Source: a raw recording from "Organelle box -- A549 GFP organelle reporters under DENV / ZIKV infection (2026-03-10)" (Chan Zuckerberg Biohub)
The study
Live A549 human lung adenocarcinoma cells, each well carrying one GFP-tagged organelle marker, were imaged in 3D on a spinning-disk confocal in two uninfected wells, a Dengue virus well and a Zika virus well. The collection lets organelle appearance be compared over time with and without infection.

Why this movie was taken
It is one of 32 uninfected control fields with this marker (wells A1 and B1); this one is from A1. It was not chosen for what it shows and may be uneventful. Two grey panels show the same field. Left: GFP-tagged NPM1, a nucleolus marker, as a maximum projection that may not span the cells' whole depth, shown with gamma 0.7; the brightest parts can saturate. Right: label-free phase reconstructed from brightfield, one plane. Scale 0.353 µm per pixel. There are only 4 frames, at 0, 6, 12 and 18 h after the first, so cells can move, divide or detach unseen between frames. Contrast is fixed; bleaching, drift and focus are not corrected. No virus was added to this well. Fields of one well may overlap and are not independent replicates.

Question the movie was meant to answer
Without virus, what do the NPM1 signal and the cells' number, shape and position look like over 18 h, and does anything change?

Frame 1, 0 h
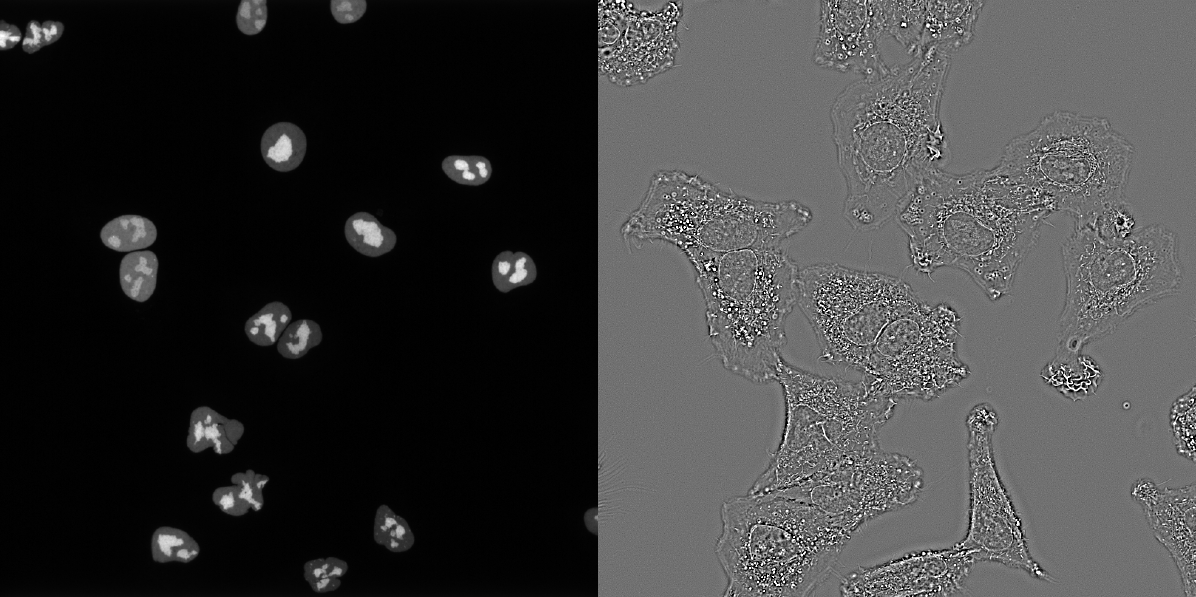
These A549 cells are in interphase and probably building ribosomes. NPM1 is known to form pentamers that condense with rRNA and ribosomal proteins into the nucleolus's outer granular component, where pre-ribosomes assemble (PMC4786410); a smaller pool exchanges with the nucleoplasm. Accordingly, NPM1-GFP here fills one to several bright, irregular nucleoli per nucleus over a dimmer nucleoplasm, and the cytoplasm is dark. In other work, blocking rRNA synthesis makes nucleoli round up and NPM1 leak out, and mitosis disperses it. The lobed nucleoli therefore fit active transcription, and none of the roughly 18 nuclei in view looks mitotic.

The cells vary. Four nuclei, an abutting pair and two cut by the upper margin, have brighter nucleoplasm and dimmer nucleoli: the nucleolus-to-nucleoplasm ratio is about 1.8, against roughly 3.6 to 5 elsewhere, with none between. That gap suggests two kinds of cell rather than a continuum. Two small, neighbouring lower nuclei carry tiny NPM1 specks outside their nucleoli and share an unusually dim nucleoplasm; they are probably sisters finishing nucleolar reassembly after a division before filming. Two other lower nuclei are deeply lobed, one with a nucleolus-free lobe, probably reflecting this cancer line's nuclear irregularity.

In phase, the cells are spread, granular and subconfluent, touching in small groups with free space to move or divide into.

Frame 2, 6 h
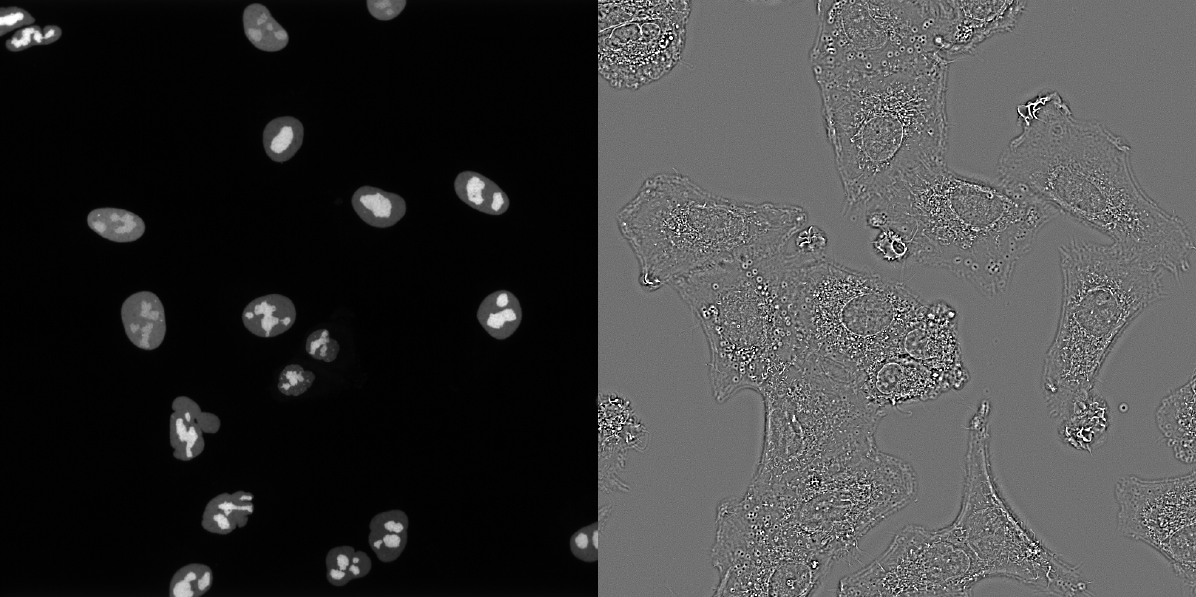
One cell has divided and its daughters are rebuilding nucleoli. Of the central abutting pair, the upper nucleus keeps its lobed nucleolus and small satellites and its projected area has grown by about a third; in place of its partner sit two small nuclei of about 90 to 100 µm², raising the count in view by about one. Mitosis itself fell between frames, but both daughters still carry tiny NPM1 foci in the nucleoplasm and a faint cytoplasmic haze. In other work, CDK1 phosphorylates NPM1 in mitosis and part of it coats the chromosomes (PMC4032110) while the rest disperses; it returns through prenucleolar bodies that feed new nucleoli around active rDNA. These foci are probably such bodies, placing the division perhaps an hour or two ago. The irregular main nucleoli show that assembly is well advanced.

The small lower pair that was speckled at 0 h has now cleared its specks, and both nuclei have enlarged by about a fifth, as expected of cells moving on through G1; this supports a division shortly before filming.

The low-contrast abutting pair has separated, yet both nuclei keep a ratio near 1.8, as do the two at the upper margin, favouring a stable cell-level trait over contact. In the other cells nucleoli stay compact and bright, so ribosome production probably continues. The lobed nuclei changed outline yet stayed lobed.

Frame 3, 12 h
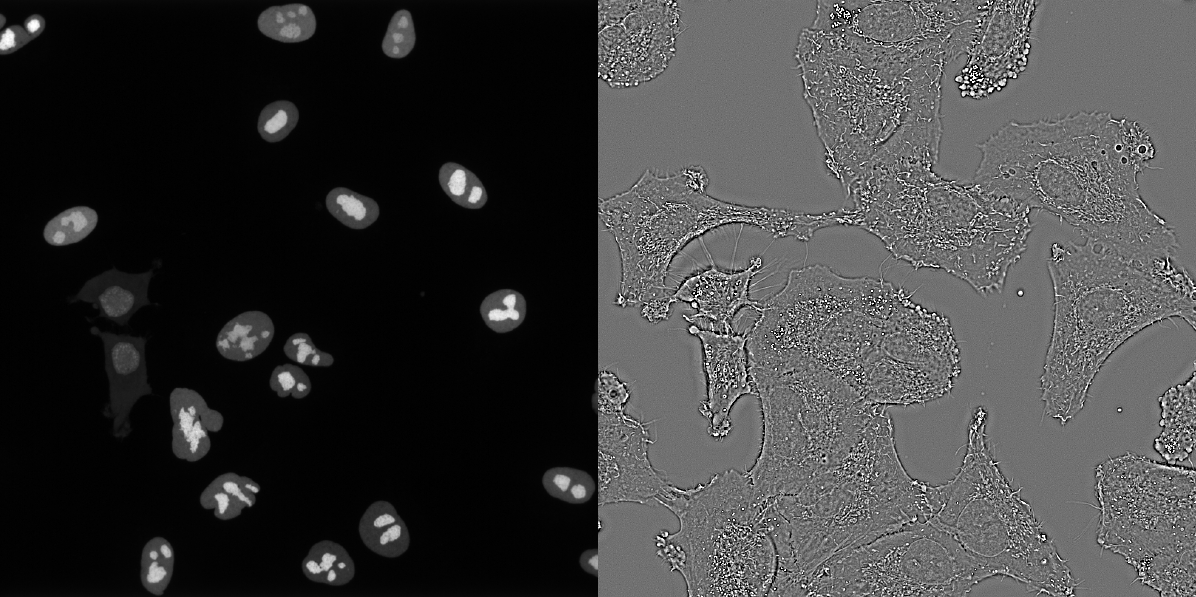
A second cell has divided, and its daughters are at an earlier stage than the 6 h pair. The lower low-contrast cell is replaced by two small cells with NPM1 spread through the cytoplasm, at roughly a fifth of its nuclear level, and fine specks in newly formed nuclei of about 100 µm², but no dominant nucleolus. They are probably within about an hour of mitotic exit: nuclear import and prenucleolar bodies have begun recovering NPM1, while nucleolar assembly lags. Both are already re-spreading; the thin threads near the upper daughter are probably retraction fibres left from mitotic rounding.

The earlier daughters show the later outcome: cytoplasmic haze and tiny foci are gone, and NPM1 fills compact, bright nucleoli in larger nuclei, one now with a protruding lobe.

Their upper neighbour's nucleus has enlarged again, to about 265 µm². Its nucleoli have dimmed by nearly a third and spread over more area, while its nucleoplasm is no brighter. NPM1 has therefore not visibly leaked out; the nucleus has probably flattened, or its nucleoli have loosened. This differs from the low-contrast cells, whose nucleoplasm is bright, and the surviving member of that pair and the two upper nuclei keep their look.

A cell at the upper margin bulges with rounded blebs, but its nucleus and nucleoli look normal, so this is not evident death. Division and traffic across the edges leave about 20 nuclei in view, besides slivers.

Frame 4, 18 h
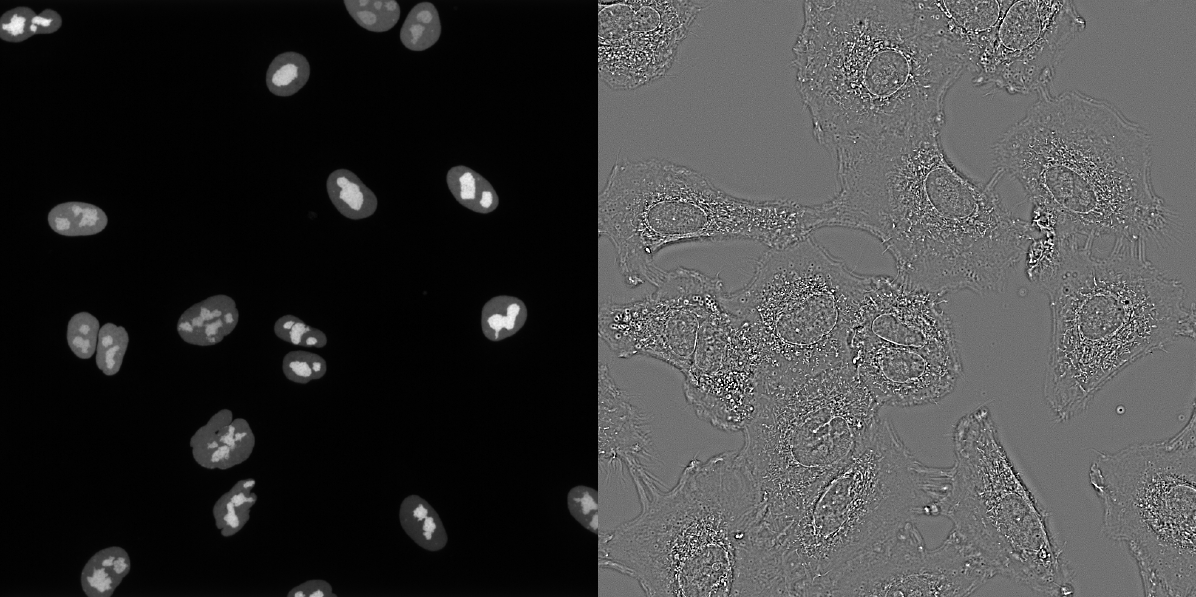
The second pair of daughters has finished rebuilding nucleoli. The cytoplasmic haze and nuclear specks are gone, and each nucleus, now about 160 to 170 µm², holds a few irregular NPM1 bodies, so NPM1 has been reimported and probably recruited around renewed rRNA synthesis. Their nucleoplasm is bright and the nucleolus-to-nucleoplasm ratio is about 2, as in their mother, so the low-contrast state has passed through mitosis to both. Such inheritance suits a lasting difference in the NPM1-GFP the cell makes or retains, although recent division could contribute. The daughters have re-spread and their nuclei now abut. Abutting does not by itself mark sisters, though: the two low-contrast nuclei at the upper margin, well apart earlier, have also come side by side.

In the older daughters, nucleoli stay compact while the nuclear outlines smooth and the protruding lobe broadens, probably as the envelope expands and spreads. The lobed nucleus below has become rounder and its nucleoli dimmer, more branched and divided, though it keeps a nucleolus-free lobe. The upper neighbour's nucleoli stay dim without any rise in its nucleoplasm.

No new division is seen within view and no clear death. One nucleus cut by the margin carries specks beside irregular nucleoli, so a recent division partly out of view is possible. The count of about 19 reflects movement across the edge. Over 18 h without virus, the clearest NPM1 dispersal accompanies division and is reversible.

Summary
Interphase A549 cells concentrate NPM1 in the nucleolus's granular component, where ribosome subunits mature, with a smaller nucleoplasmic pool. At 0 h about 18 nuclei show this arrangement in one to several irregular nucleoli. Mitosis is known to disperse NPM1, and nucleoli re-form as rRNA transcription resumes.

Two divisions occurred in view, both between frames. By 6 h one central cell had become two daughters with faint cytoplasmic NPM1, tiny foci and well-advanced nucleoli. By 12 h those nucleoli were compact. Also by 12 h, the lower low-contrast cell, whose nucleus had enlarged by 6 h, had become two daughters with cytoplasmic NPM1 and finely speckled nuclei. By 18 h they had re-spread, cleared the haze and rebuilt several nucleoli. Recovery therefore took at most about 6 h after the 12 h frame; the exact interval is unknown. A third, small pair was speckled at 0 h, cleared by 6 h and enlarged through 12 h, so it had probably divided just before filming.

Other cells kept nucleolar NPM1 while crawling, reshaping and remodelling their nuclei. rRNA synthesis itself was not measured.

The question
Without virus, NPM1 stayed nucleolar in non-dividing cells at all four times, though nucleolar number, shape and brightness drifted. Cells fell into two groups, with nucleoli about 4 times or about 1.8 times as bright as the nucleoplasm, and no tracked non-dividing cell went from one to the other. The strongest redistribution followed division (6 and 12 h) and had reversed by 12 and 18 h, respectively.

Nuclei in view numbered about 18, 19, 20 and 19, leaving out slivers; two divisions added cells, while movement across the edges also changed the count. Cells migrated, extended and retracted, and one blebbed at 12 h, but they stayed mostly spread and subconfluent, without clear death.

The movie answers this clearly for these cells at these times, but only partly for the uninfected condition: one field, few divisions and 6 h gaps. It cannot show any virus effect.

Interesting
1. Two divisions among roughly 18 cells in 18 h are few for A549, for which one study measured a 23.6 h doubling time (PMC7781920); about 12 would be expected. Three other control fields, one from this well, rose from about 14, 15 and 22 nuclei to 21, 28 and 29, through division and migration together. The shortfall is therefore probably local, from chance, cell-cycle clustering or cells leaving, rather than a general block by medium or light. Confidence is moderate; count divisions in all control fields, with EdU labelling.

2. Low contrast looks like a distinct, inherited state: four nuclei had it at 0 h, and a low-contrast mother gave two low-contrast daughters. Two other-well control fields show the same two groups. Brighter nucleoplasm with dimmer nucleoli is hard to explain by expression level alone; a mixed population whose tagged NPM1 differs in form or nucleolar retention is a guess. The first pair's upper neighbour is different: its nucleoli dimmed without a brighter nucleoplasm, probably from flattening. The pattern is clear, but its cause is not. Clone both kinds, compare tagged and untagged NPM1 by blot and sequencing, measure NPM1 in 3D, and label new rRNA with 5-ethynyluridine.

3. A lobed nucleus kept a nucleolus-free lobe at all four times, yet became rounder by 18 h as its nucleoli grew dimmer and more divided. Envelope mechanics may reshape chromatin and nucleoli together, or both may follow cell-cycle progression. Confidence in the shape change is good; coupling is a guess. Image lamin and DNA in 3D, then alter lamin levels or actomyosin tension.

